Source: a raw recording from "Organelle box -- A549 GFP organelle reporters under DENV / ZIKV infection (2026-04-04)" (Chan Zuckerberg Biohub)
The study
Live A549 human lung adenocarcinoma cells, each well carrying one GFP-tagged organelle marker (seven markers in all), were filmed in 3D on a spinning-disk confocal, either uninfected or given Dengue or Zika virus. The collection allows each organelle to be compared across these conditions.

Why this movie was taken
It is one of nine fields from the Zika-infected PEX3 well (D6); the companion movies show other fields of this well, the Dengue well (D5) and the uninfected well (D4). Fields of one well may overlap and are not independent replicates. Nobody chose this field for what it shows. Left panel: GFP-PEX3, marking peroxisomes, as a maximum projection that may not span the whole cell depth, shown with gamma 0.7 and fixed contrast; the brightest parts can saturate. Right panel: label-free phase of the same field, one plane. No channel reports which cells are infected. Five frames, at 0, 6, 12, 18 and 24 h after the first; filming began a few hours after virus was added, dose not given. Cells can move, divide or detach unseen between frames. Scale 0.352 µm per pixel. Bleaching, drift and focus are not corrected.

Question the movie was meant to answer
Do the amount, brightness or distribution of the peroxisome signal, or the cells' shape and number, change over 24 h in the Zika-infected well, and if so how?

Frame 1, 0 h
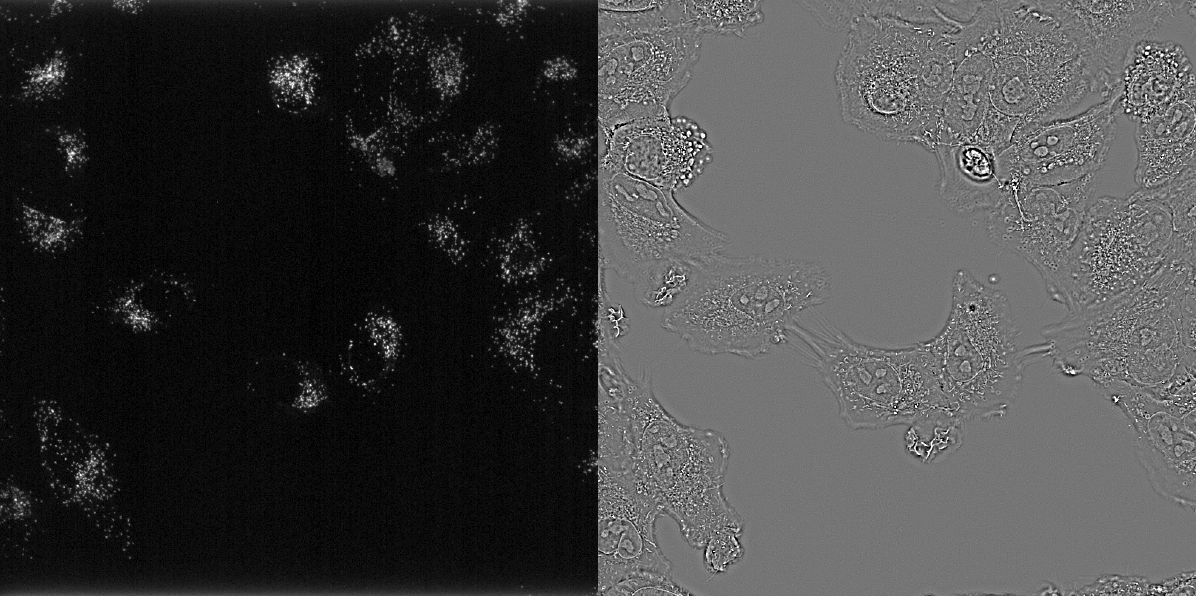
These A549 lung epithelial cells carry GFP on PEX3, a peroxisomal membrane protein that docks PEX19 as it delivers newly made membrane proteins. Peroxisomes oxidise lipids, detoxify peroxide and, in other work, host MAVS, which helps trigger antiviral signalling. Zika replicates on remodelled ER; flavivirus capsid proteins have been reported to bind PEX19, and peroxisome loss has been described in some infected cells. The movie asks whether peroxisomes or the cells themselves change over a day with virus, though nothing here identifies infected cells.

A few hours after virus addition, most cells look viable: they are flat and spread, with clear nuclei and nucleoli, and form loose islands joined by thin processes across open substrate. Their peroxisomes are abundant, separate puncta excluded from the nucleus. Many cells gather them to one side of it, probably around the microtubule-organizing centre, while others disperse them more widely. Brightness differs between cells, perhaps through unequal reporter expression. A few cells already look abnormal: one is compact and refractile with a hazy patch instead of clear puncta, possibly dying or mitotic, and two others have vesicle- or bleb-covered surfaces. So early, these cannot be attributed to Zika; this is the baseline.

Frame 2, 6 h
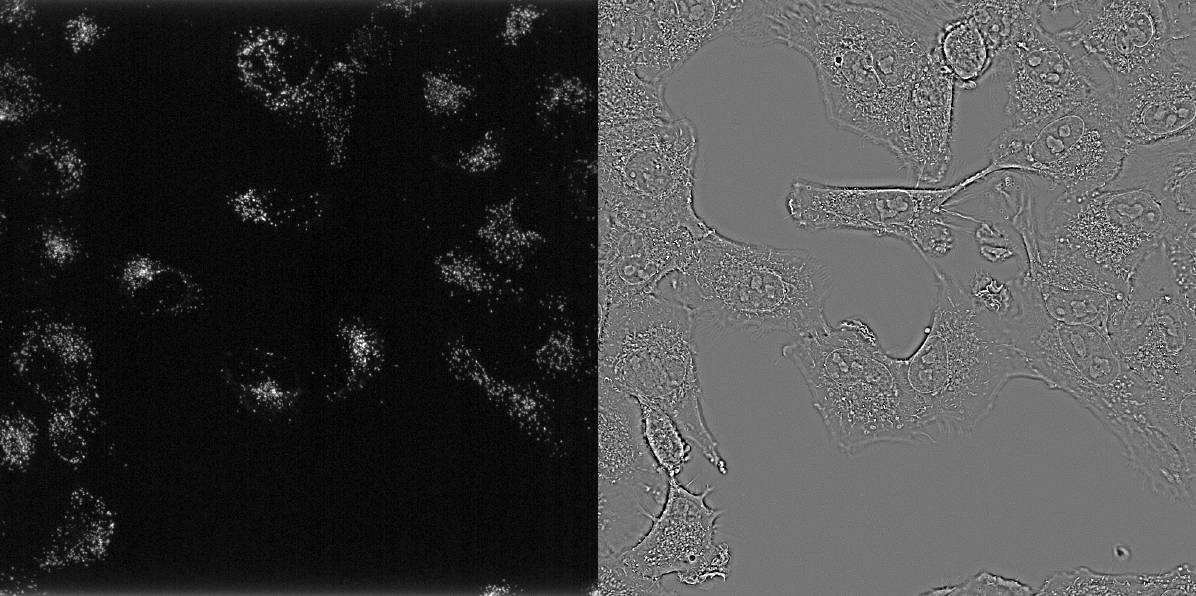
Over these six hours the cells mainly migrate and change their contacts, and their peroxisomes persist. The central pair now joins the neighbouring island through broad, thin lamellae. Another cell has stretched into the open gap with a long, thin process behind it. Its peroxisomes cluster between the nucleus and the free end, as expected if its microtubule-organizing centre faces forward, though no microtubule marker confirms this.

PEX3 still marks many separate puncta at broadly similar brightness, with no sign of widespread peroxisome loss. Near the top, what is probably the same cell has loosened its compact cluster into a ring around the nuclear region.

The bleb-covered surfaces are no longer evident where they were, so those cells may have recovered or moved; this weakens any reading of them as early viral damage. The refractile cell and its hazy patch are also gone, fate unknown. Another cell has rounded up, and one at the lower left has drawn in to a spiky outline. These are isolated changes that migration, division or stress could each explain.

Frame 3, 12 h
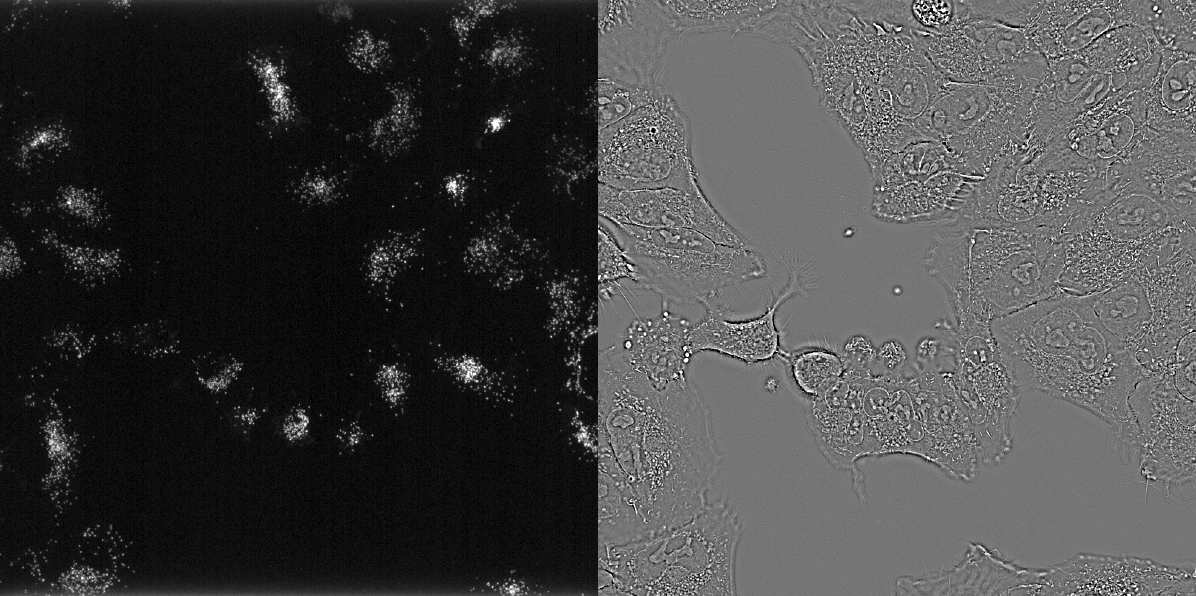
The cells are still rearranging, and in most of them the peroxisomes are regrouping without being lost. The stretched cell no longer occupies the open gap. If it is the cell now at the island's edge, its free end retracted, which weakens my earlier guess that its peroxisomes marked the leading side. Where the central pair lay, several smaller nuclei and separate peroxisome patches now crowd together. Division could explain this, as could arriving neighbours, but no mitosis was caught.

PEX3 puncta remain plentiful. Two cells in the right-hand island hold theirs in tight, bright clusters, while nearby cells keep theirs dispersed. Microtubule-based gathering probably concentrates existing peroxisomes there, since packing alone raises local brightness; infection or cell-cycle state could contribute.

Rounded blebs line the central group, beside a rounded cell that retains peroxisomes and a contracted cell with retraction fibres. A refractile, vesicle-filled cell at the top edge may be dying: like the refractile cell at 0 h, it shows a PEX3 haze without clear puncta, from lost peroxisomes or simply from lying out of focus. Such local stress cannot be assigned to Zika, and most cells remain spread with clear nuclei.

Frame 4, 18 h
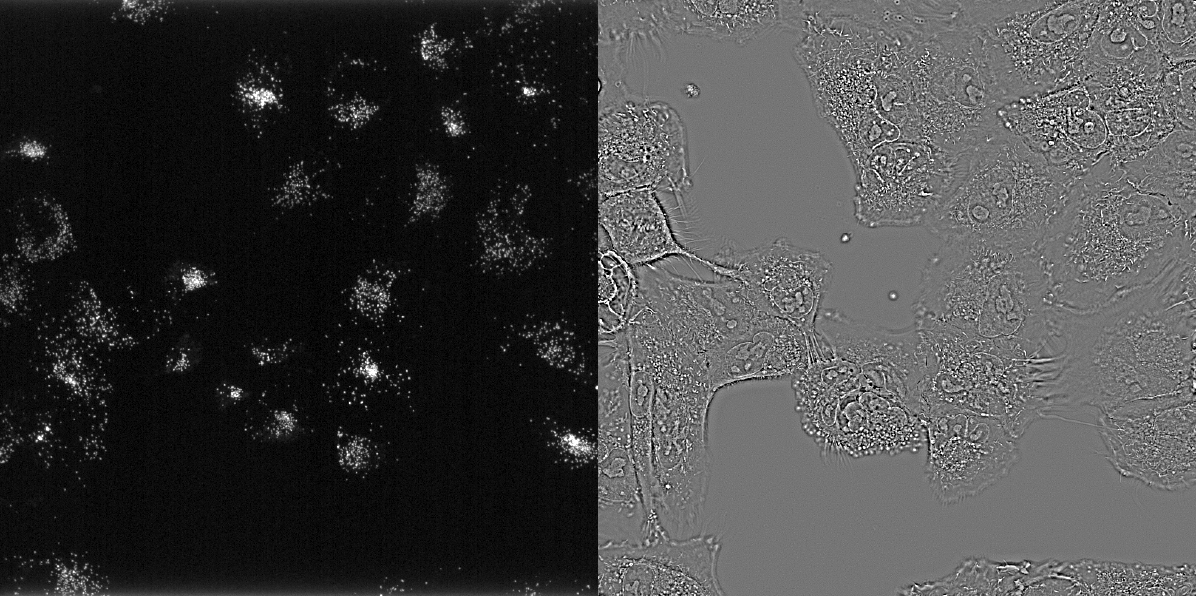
The cells are closing ranks in one place and starting to contract in others, and their peroxisomes persist through both. Cells from the left-hand island now bridge to the central group, and their shared free edge bows inward as if under actomyosin tension. The rounded cell, the contracted cell beside it and the gap-facing blebs are gone; at least one of these cells probably flattened into the bridge, so some of that stress or rounding was transient. The refractile cell at the top edge has also disappeared, its fate unknown.

The central group itself has not recovered. Its crowded cells now overlap in folded outlines, and small rounded beads, blebs or vesicles, stud its lower margin, which was smooth at 12 h. In the left-hand island one cell has drawn in to a taut body with retraction fibres, its peroxisomes ringing the nuclear region, beside another with thick, folded margins. Crowding, early death or viral stress could each explain this. Most other cells remain spread with clear nuclei.

PEX3 still marks abundant separate puncta without a field-wide drop in brightness, and the beaded cells keep compact clusters. Near the top, what is probably the same cell has condensed its elongated band into a compact cluster with scattered outliers, while the tight clusters of the right-hand island are less prominent. Such two-way change suggests shifting microtubule-based positioning rather than a steady infection-driven collapse.

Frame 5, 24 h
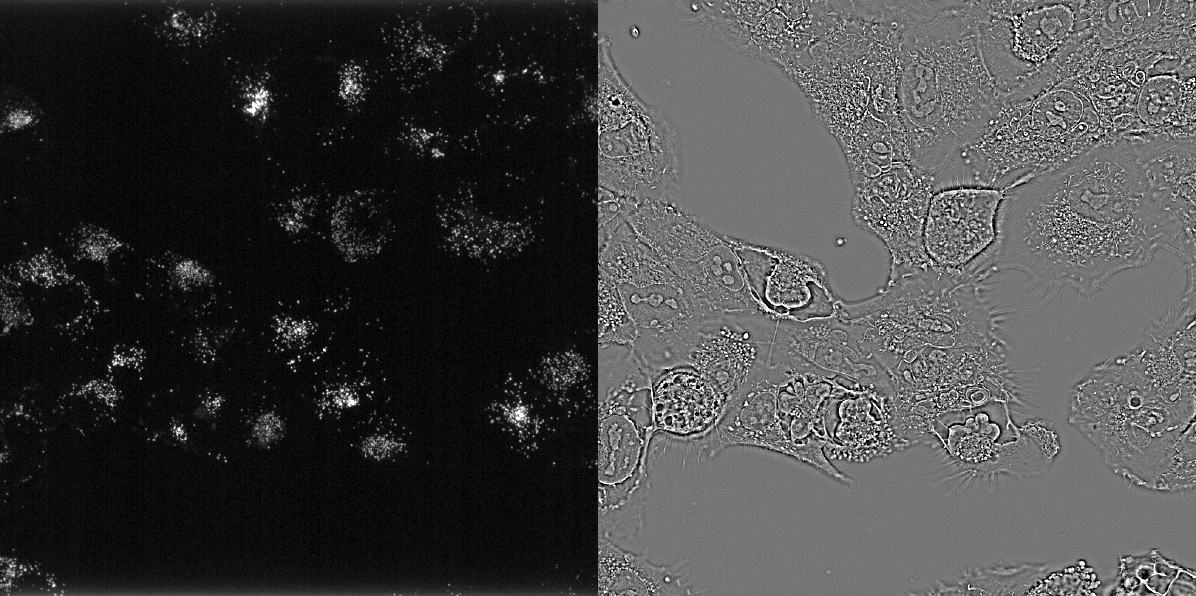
Many cells have contracted, rounded or blebbed at once, far more than at 18 h, while the sheet reorganises around them. One cell in the left-hand group is round and packed with vesicles, its neighbour toward the gap has drawn in between thin processes, and a cell on the central group's lower margin carries large blebs. The cells that were beaded and folded at 18 h, in the same place, are now more contracted, with deep folds and large rounded lobes, so here the damage has progressed rather than resolved. The central group has also parted from the right-hand cells, where strained processes linked them at 18 h.

Actomyosin contraction probably drives these changes. Early Zika cytopathic effect is a plausible cause: infected A549 cells in other work begin rounding about a day after a moderate dose [PMC9431523]. Mitotic rounding explains a vesicle-packed or folded cell poorly. Fields of the uninfected well show only scattered abnormal cells at this time, which argues against imaging stress or crowding alone, but one well per condition and no infection marker leave the cause open.

Peroxisomes remain even in these abnormal areas. In the vesicle-packed cell most puncta crowd along one margin, perhaps displaced by the vesicles. In the compact, dark-rimmed cell below the upper island, PEX3 puncta form a dimmer arc around a probable nucleus; nearby cells hold bright clusters. Contraction therefore appears without evident field-wide peroxisome loss.

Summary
A549 cells move by extending lamellae and contracting actomyosin, while microtubules probably set where their peroxisomes sit. PEX3 stayed in separate puncta outside the nucleus in nearly all cells; two refractile cells, at 0 and 12 h, showed only haze. At 0 h most cells were spread in loose islands, and a few were compact or blebbed. By 6 h one cell had stretched across the gap and the central pair had joined the neighbouring island. By 12 h several smaller nuclei and separate peroxisome patches crowded where that pair had been, probably through division or arrivals, and two cells in the right-hand island held tight, bright clusters. By 18 h those clusters had loosened and left-hand cells bridged to the central group, whose lower margin had become beaded and folded. By 24 h that area had contracted further, many other cells had rounded or blebbed, and the central group had parted from the right-hand cells. Peroxisomes persisted in most of these abnormal cells. Their positions changed repeatedly, without evident field-wide loss.

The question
Partly. Peroxisome amount does not fall: detected puncta rise by about a quarter from 0 to 24 h, in step with the area covered by cells (53 to 65%), so puncta per covered area are unchanged and signal per covered area nearly so. Saturation, focus, bleaching and limited depth could hide modest change or loss in single cells. Other Zika and uninfected fields vary in both directions by more than this, so no Zika-specific loss is evident. Distribution changes within individual cells and in both directions: tight clusters stand out at 12 h, some relax by 18 h, and others are compact at 18 and 24 h.

Cell shape changes most clearly. Strongly contracted or refractile areas make up 0–2% of the cell-covered area through 12 h, about 4% at 18 h and 13% at 24 h. At 24 h two other Zika fields reach 6–7%, while three uninfected fields stay at 1–2%. The timing fits Zika cytopathic effect in A549 cells elsewhere [PMC9431523]. With one well per condition, unknown dose and no infection marker, this supports a viral cause without proving it. Cell number shows no collapse and may rise in the central group by 12 h, though migration confounds counting. Cell cover peaks at 18 h.

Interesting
1. Peroxisome spread follows cell spreading only loosely. The large, flat right-hand cell scatters its peroxisomes at 18 and 24 h (about 10 µm radius), but two spread cells at 12 h pack theirs within 3 µm, and the contracted, dark-rimmed cell at 24 h spreads its own in an arc. Microtubule layout or cell-cycle stage may matter more than area. Confidence is low. Test: correlate cell area with cluster radius in all wells, then add nocodazole.

2. The small central cells at 12–24 h each hold few puncta, some over a dim haze. Division may have split a limited peroxisome pool; the haze could be out-of-focus light or PEX3 in another membrane, such as the ER. Confidence is low. Test: film every 10 minutes, count peroxisomes through full depth, and co-label PEX14 and ER.

3. Cells bead at 18 h and contract at 24 h, with vesicles or large blebs, yet most keep peroxisomes. Viral damage could precede visible peroxisome loss: in infected astrocytes peroxisomal proteins had fallen by 24 h but much more by 48 h [PMC6678468], and Zika causes vacuole-forming death in some other cells [PMC6971992]. Confidence is moderate that contraction exceeds the uninfected fields, low for the mechanism. Test: stain NS3 or envelope and a death marker, with replicate wells filmed to 48 h.

